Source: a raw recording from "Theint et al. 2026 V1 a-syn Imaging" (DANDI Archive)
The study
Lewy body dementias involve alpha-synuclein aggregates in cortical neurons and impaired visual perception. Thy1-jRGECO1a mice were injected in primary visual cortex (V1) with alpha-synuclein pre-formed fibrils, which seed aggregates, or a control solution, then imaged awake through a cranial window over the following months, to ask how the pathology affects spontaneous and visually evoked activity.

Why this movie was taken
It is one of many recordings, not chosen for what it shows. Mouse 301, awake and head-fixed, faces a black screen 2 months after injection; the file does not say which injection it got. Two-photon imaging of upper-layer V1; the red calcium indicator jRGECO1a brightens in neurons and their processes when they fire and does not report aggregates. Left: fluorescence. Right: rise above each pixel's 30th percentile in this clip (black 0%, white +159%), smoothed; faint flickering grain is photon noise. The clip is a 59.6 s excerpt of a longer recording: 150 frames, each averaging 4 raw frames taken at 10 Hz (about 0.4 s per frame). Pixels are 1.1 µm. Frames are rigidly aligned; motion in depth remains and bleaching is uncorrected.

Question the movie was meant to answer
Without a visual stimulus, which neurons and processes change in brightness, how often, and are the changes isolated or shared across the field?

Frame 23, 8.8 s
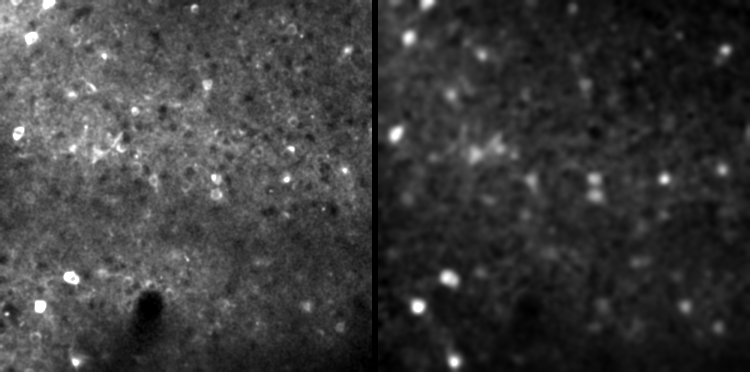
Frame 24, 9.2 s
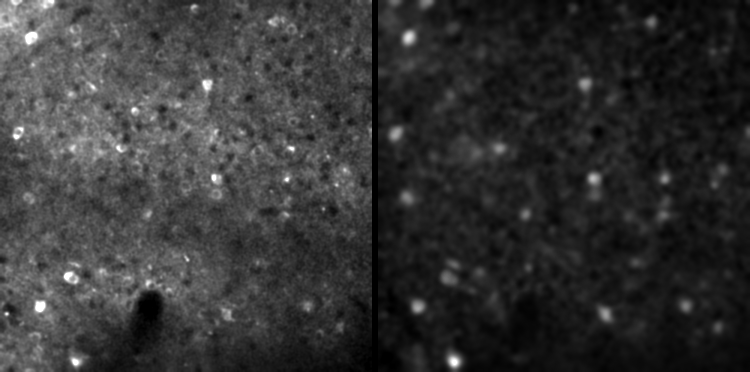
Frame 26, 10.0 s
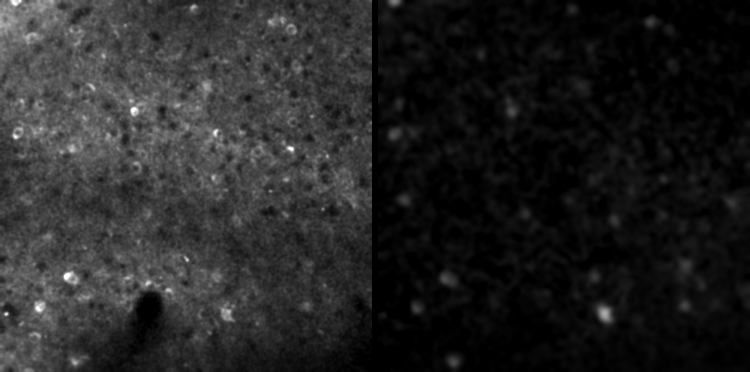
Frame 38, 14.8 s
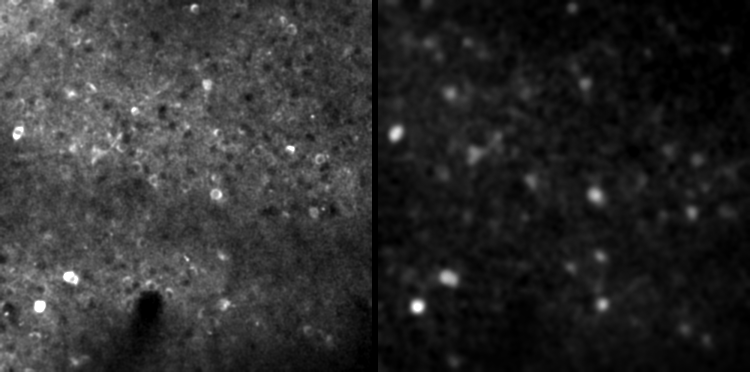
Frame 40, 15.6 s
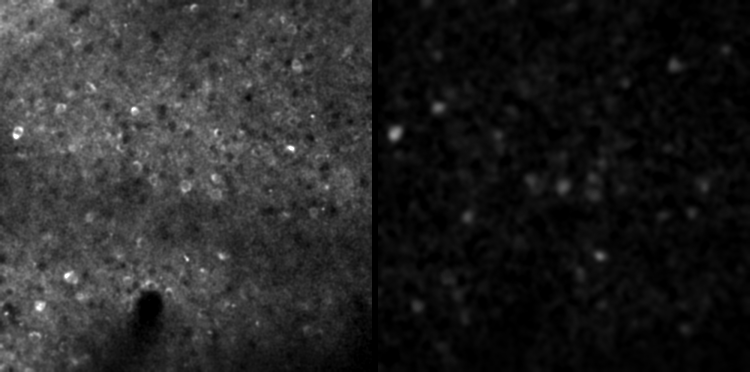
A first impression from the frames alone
A spatially dispersed group of neurons recurs with similar membership across several events. The left and right mid-field cells, the field-edge cell and the upper-left cell are bright together at 9.2 s and 22.0-23.6 s. Most of them (left mid-field weak) reappear at 28.8 s, just before the 29 s event. They also hold signal while neighbours and neuropil decay at 22.4 s. The notes stress turnover of participants, but this set looks like a recurring ensemble within that turnover. Cortical ensembles that replay spontaneously are known from other work. Whether this one exceeds chance is untested, since all four are active cells that could coincide through shared drive.

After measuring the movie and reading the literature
Scattered brain cells fire together repeatedly, then stop
In one clip from an awake mouse facing a black screen, 4 of 164 measured visual-cortex neurons (7 of 164 by a looser count) brightened together in several episodes within the first 31 seconds, more than field-wide activity predicts, and then stopped doing so.

Neurons in visual cortex fire in shifting combinations even with nothing to see. The first reader noticed four well-separated cells that seemed to return together and suggested a recurring ensemble.

What most limits that idea comes first. A group chosen only from the strongest cells of the 9 s event does not reliably recur: for frames 46-80, p is 0.16, 0.08, 0.03 and 0.08 for groups of 4, 8, 12 and 26. After frame 80 the four cells' shared signal is about zero. The same cells cannot be found in 5 of 5 other movies, because none shows this field. Behaviour was not recorded, so drive by running or arousal is untested.

The observation itself holds. Four of 164 cells rise together at 9 s (64-134%), 22.0 s (70-167%) and 23.6 s (84-147%). At 28.8 s three rise by 88-123% and the left mid-field cell by 34%, as described. All four are above threshold in 14 of 150 frames; shuffles preserving cell and frame totals give 1.5, never above 6. After removing population activity and neuropil their correlation is about 0.6, and stays there under a nonlinear, lagged population model and after deconvolution (0.54). Corrected for searching among groups, however, p is 0.043. Event onsets coincide only weakly, and r falls to 0.33 when clipped frames, which include most episodes, are dropped.

The cells keep their brightness better than others at 23.6 s (0.86-1.23 of the 22.0 s level, against 0.44), though at 22.8 s two of the four had dropped like the rest. Six of 8 cells sustained through frames 59-62 had also been active in both frames of the 9 s event, with 1.3 expected under equal activity. Three more cells, (28,197), (257,262) and (307,306), join each core episode, making 7 of 164, but those episodes were chosen with the group in view.

Motion does not explain it: focus is near normal at frames 60, 72 and 73. Averaging 0.4 s hides firing order but cannot create shared episodes of seconds. Taking one minute of a five-minute recording could make a passing state look like a recurring group.

All 5 other movies contain some above-chance four-cell group, and in only 1 of 5 does the first-half best group clearly persist; in the main clip it does not. Such passing groups are ordinary here. Recurring and transient spontaneous ensembles in awake mouse V1 are established (PMC8376248). The source paper could not be read. Real coactivity is likely; a standing ensemble, its mechanism and any link to synuclein are not shown.

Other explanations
(1) Behavioural or arousal bout recruiting particular cells. For: active cells per frame fall from 12.8 to 4.9 after frame 80, with the group. Against a uniform drive: the group is only at 13-30% at the largest population event, frame 3, having been higher at frames 1-2. Untestable: no running, whisking or pupil data. About 0.6; it overlaps with the word 'ensemble'.
(2) Coincidence among active cells, helped by choosing the group by eye. For: corrected p only 0.043; blind group from one event mostly fails; onset test weak. Against: swap null and regression. About 0.17.
(3) Motion or focus. For: texture correlation dips at events (0.81-0.84, median 0.865) and correlates -0.41 to -0.53 with the four traces. Against: frames 60, 72 and 73 are at 0.848-0.850 while three or four cells are bright, and three static puncta vary by 7-9%. About 0.03.
(4) Indicator decay joining events: A-C fall to 0.21-0.25 two frames after frame 77 (D 0.55); deconvolved r 0.54. Not sufficient.
(5) Processing. Averaging 4 raw frames (0.4 s) could merge firing up to 0.4 s apart and hide order, but could not make distant cells share episodes of seconds. Display clipping flattens peaks and would not create common timing. Rigid alignment leaves depth motion (rival 3). Excerpting 600 of 3,000 frames could make a brief state look like a recurring group, and cannot be excluded. Both panels come from the same pixels, so they are not independent evidence.
(6) Fibril pathology: injection unknown; untestable.

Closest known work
Nearest: PMC8376248 (opened), Long-term stability of cortical ensembles. Same: awake mouse V1 layer 2/3, spontaneous activity, scattered coactive groups tested against circularly shifted rasters, both stable and transient (single-session) groups. Differs: GCaMP6, 5 min sessions over weeks, blue screen, locomotion measured, no fibril model. Left as new: nothing established; only the within-minute appearance and loss of one group in one clip.
PMC8643497 (opened): striatal alpha-synuclein fibrils, S1, awake; pairwise correlation raised during whisking, unchanged when stationary. Differs: area, 9 months, no recurring groups.
PMC8853659 (opened): human MEG and pupil; not a test.
PMC9197391, PMC11015011: abstracts only; ensembles in mouse visual cortex.
Miller et al. 2014, cited in PMC8376248, not opened.

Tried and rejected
Field matching to two same-mouse movies: no match. Onset coincidence: weak. Group defined from event 23 alone: p 0.16, 0.08, 0.03, 0.08 for sizes 4, 8, 12, 26 in frames 46-80; none significant in 81-150. Group after frame 80: lost. Removing clipped frames: r 0.33. Core-event count, 7 of 164 cells against 0.9 expected, used events picked with the group in view, so it is descriptive. Not runnable: full recording, evoked sessions of the field, behaviour, injection identity, raw 10 Hz timing.

